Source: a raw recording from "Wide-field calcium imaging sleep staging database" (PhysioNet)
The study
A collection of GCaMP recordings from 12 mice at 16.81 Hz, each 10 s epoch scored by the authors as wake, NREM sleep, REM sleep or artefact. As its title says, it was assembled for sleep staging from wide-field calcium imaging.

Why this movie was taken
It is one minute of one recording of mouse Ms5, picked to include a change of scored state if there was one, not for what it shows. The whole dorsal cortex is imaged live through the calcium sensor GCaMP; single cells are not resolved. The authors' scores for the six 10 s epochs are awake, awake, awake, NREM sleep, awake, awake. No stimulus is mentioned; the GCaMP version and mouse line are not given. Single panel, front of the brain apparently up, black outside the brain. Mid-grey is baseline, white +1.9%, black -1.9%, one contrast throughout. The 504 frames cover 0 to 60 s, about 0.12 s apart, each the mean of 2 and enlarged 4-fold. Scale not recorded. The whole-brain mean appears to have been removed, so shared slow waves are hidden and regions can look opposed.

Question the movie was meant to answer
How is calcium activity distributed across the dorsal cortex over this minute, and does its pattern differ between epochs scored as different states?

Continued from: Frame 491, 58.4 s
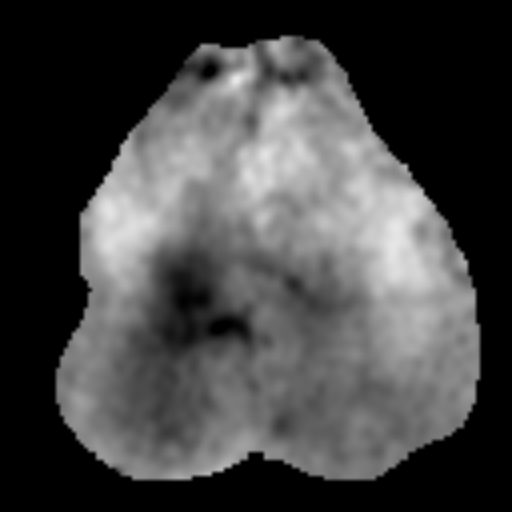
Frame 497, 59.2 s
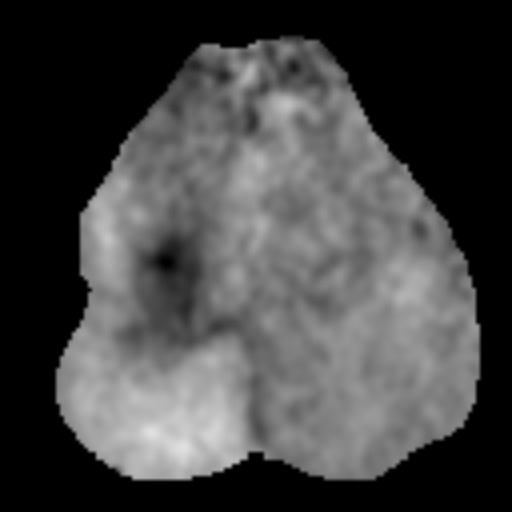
Left visual cortex switches from below average to well above it in under a second, while its right counterpart stays near average, still in an epoch scored awake. It recovers from about 0.9% below average at 58.4 s to roughly average by 58.8 s, then jumps to about 1.4% above between 58.9 and 59.2 s, a speed that suits synchronous firing better than blood flow. Mean removal cannot create such a one-sided change. Similar left-biased visual rises near 34 and 36 s were scored NREM, so this pattern does not mark sleep either. Local recurrent or thalamic input could drive it, though unequal blood effects between hemispheres remain possible.

Lateral somatosensory and medial motor cortex meanwhile wind down, the right side almost to average. Left medial somatosensory-parietal cortex recovers by more than half, but a focus just ahead of and lateral to it sinks to about 1.1% below average as the burst ends, so mean removal during the lateral burst was not its main cause; local quiet or blood absorption fits better. The vein-like streak at the low's back edge weakens only slightly and still borders the brightening visual cortex at 59.2 s.

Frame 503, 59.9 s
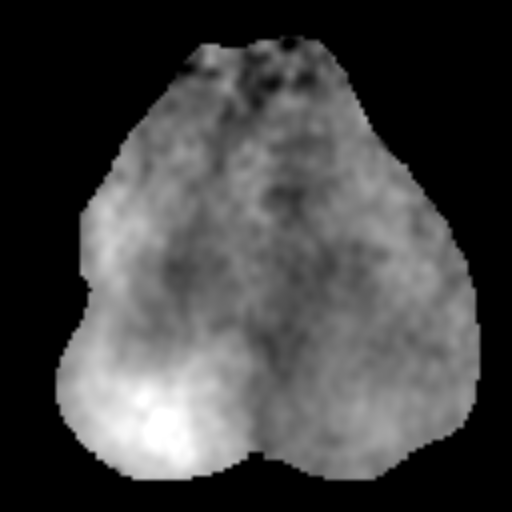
Left visual cortex drives its burst to the top of the display range by 59.4 s and holds it there to the end, while right visual cortex rises only faintly; the score is still awake. From about 59.5 s the activity contracts away from the midline toward a posterolateral core, so medial visual or retrosplenial populations probably quieten first, with GCaMP decay prolonging the rest.

The left somatosensory low ahead of it shrinks steadily from 59.3 s although visual cortex stays high, the opposite of what mean removal would produce; local firing probably returns, or blood absorption clears. Right medial sensorimotor-parietal cortex instead drifts mildly low. The vein-like streak bordering visual cortex fades only in the last few tenths of a second.

Over the minute, sensorimotor surges, parietal lows and left-biased visual bursts occur in both scored states. One slower change stands out: medial somatosensory-parietal cortex averages lower from the NREM epoch onward and is lowest in the last 20 s, on both sides, so it outlasts the score of sleep. With one NREM epoch and the shared signal removed, these maps show no clear state signature.

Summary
The dorsal cortex works as connected motor, somatosensory, parietal, retrosplenial and visual areas, and GCaMP reports their pooled firing relative to the brain-wide average. Its main recurring event was a two-sided sensorimotor surge lasting about one to two seconds, seen near 5.7, 22.1-23.4, 40.1, 42.5, 53.7 and 58.3 s, with a mainly right-sided one at 43.8 s. Lateral somatosensory cortex sometimes led motor cortex (5.7-6.4 s on the right, 53.3-53.8 s), consistent with corticocortical recruitment, though thalamic input or movement could drive both. Activity also moved forward, on the left alone at 11.9-12.5 s and from posterior to sensorimotor cortex on both sides at 19.8-21.7 s. Between surges the map was nearly flat (4.5, 18.0 s) or held smaller local patches.

Medial somatosensory-parietal cortex often went low, and its average sank over the minute: on the left from about -0.1% in the first 30 s to -0.6% in the NREM epoch and -1.0% in the last 20 s, with a parallel fall on the right. Left visual cortex swung on its own, rising at 34.2 s and 59.2-59.9 s and falling at 53.3 s. Olfactory bulb and midline sinus signals came and went (8.7, 37.2, 57.5 s), probably partly through blood or motion. The score became NREM at 30 s and awake at 40 s without an obvious switch in the map.

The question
The movie answers this partly. It shows that relative activity is regional and changes within a second: sensorimotor cortex is high and posterior cortex low at 21.7 s, visual cortex is mildly high on both sides and sensorimotor cortex low at 27.0 s, and left visual cortex is high at 59.9 s.

It does not show a clear state difference. Sensorimotor surges, parietal lows and left-biased visual rises occur in awake epochs (21.7, 53.2, 59.9 s) and in the NREM one (34.0-39.6 s). Regional contrast in the NREM epoch (mean within-epoch variation 0.41%) lies inside the awake range (0.34-0.54%). Left-right similarity is the lowest of the six epochs (0.46 against 0.52-0.75), but in another minute of the same mouse the single NREM epoch has the highest, so neither is a signature. The medial low deepens with NREM but does not lift when the score returns to awake. None of this shows that the states are alike: there is one 10 s NREM epoch, drowsiness may cross scoring boundaries, and mean removal hides the shared slow waves most expected to distinguish NREM.

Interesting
1. Left visual cortex rises far more than the right at 34.2 and 59.4 s, and falls further at 53.3 s. In another minute of this mouse both visual areas rise together, the right if anything more, which argues against fixed differences in expression or optical clarity and for locally generated activity or changing callosal coupling. The asymmetry is clear; its cause is uncertain. Compare both sides over the full recording, with visual stimulation of each eye and a calcium-independent reflectance channel.

2. Medial somatosensory-parietal cortex goes low with the 53.7 s surge, and again two to three seconds after it. The first may be local quiet or mean removal. The second is late for blood absorption, which usually trails activity by about 0.6-1.5 s (PMC5648115, PMC7758068), and other surges show no fixed delay, so local quiet is at least as likely. Confidence is moderate. Restore the mean, check the haemoglobin correction and record spikes there.

3. Bulb and posterior sinus signals tend to be low at sensorimotor surges and higher about three seconds later (averaged over 11 surges, from -0.6% to +0.3% in the posterior sinus), with sharp collapses near 39.6 and 58.4 s. This could mark movement, sniffing or a vascular change with brief arousal, but mean removal would by itself push non-participating regions down at each surge. The link is tentative. Test it with video, respiration, pupil and EMG recordings, aligned to many surges.

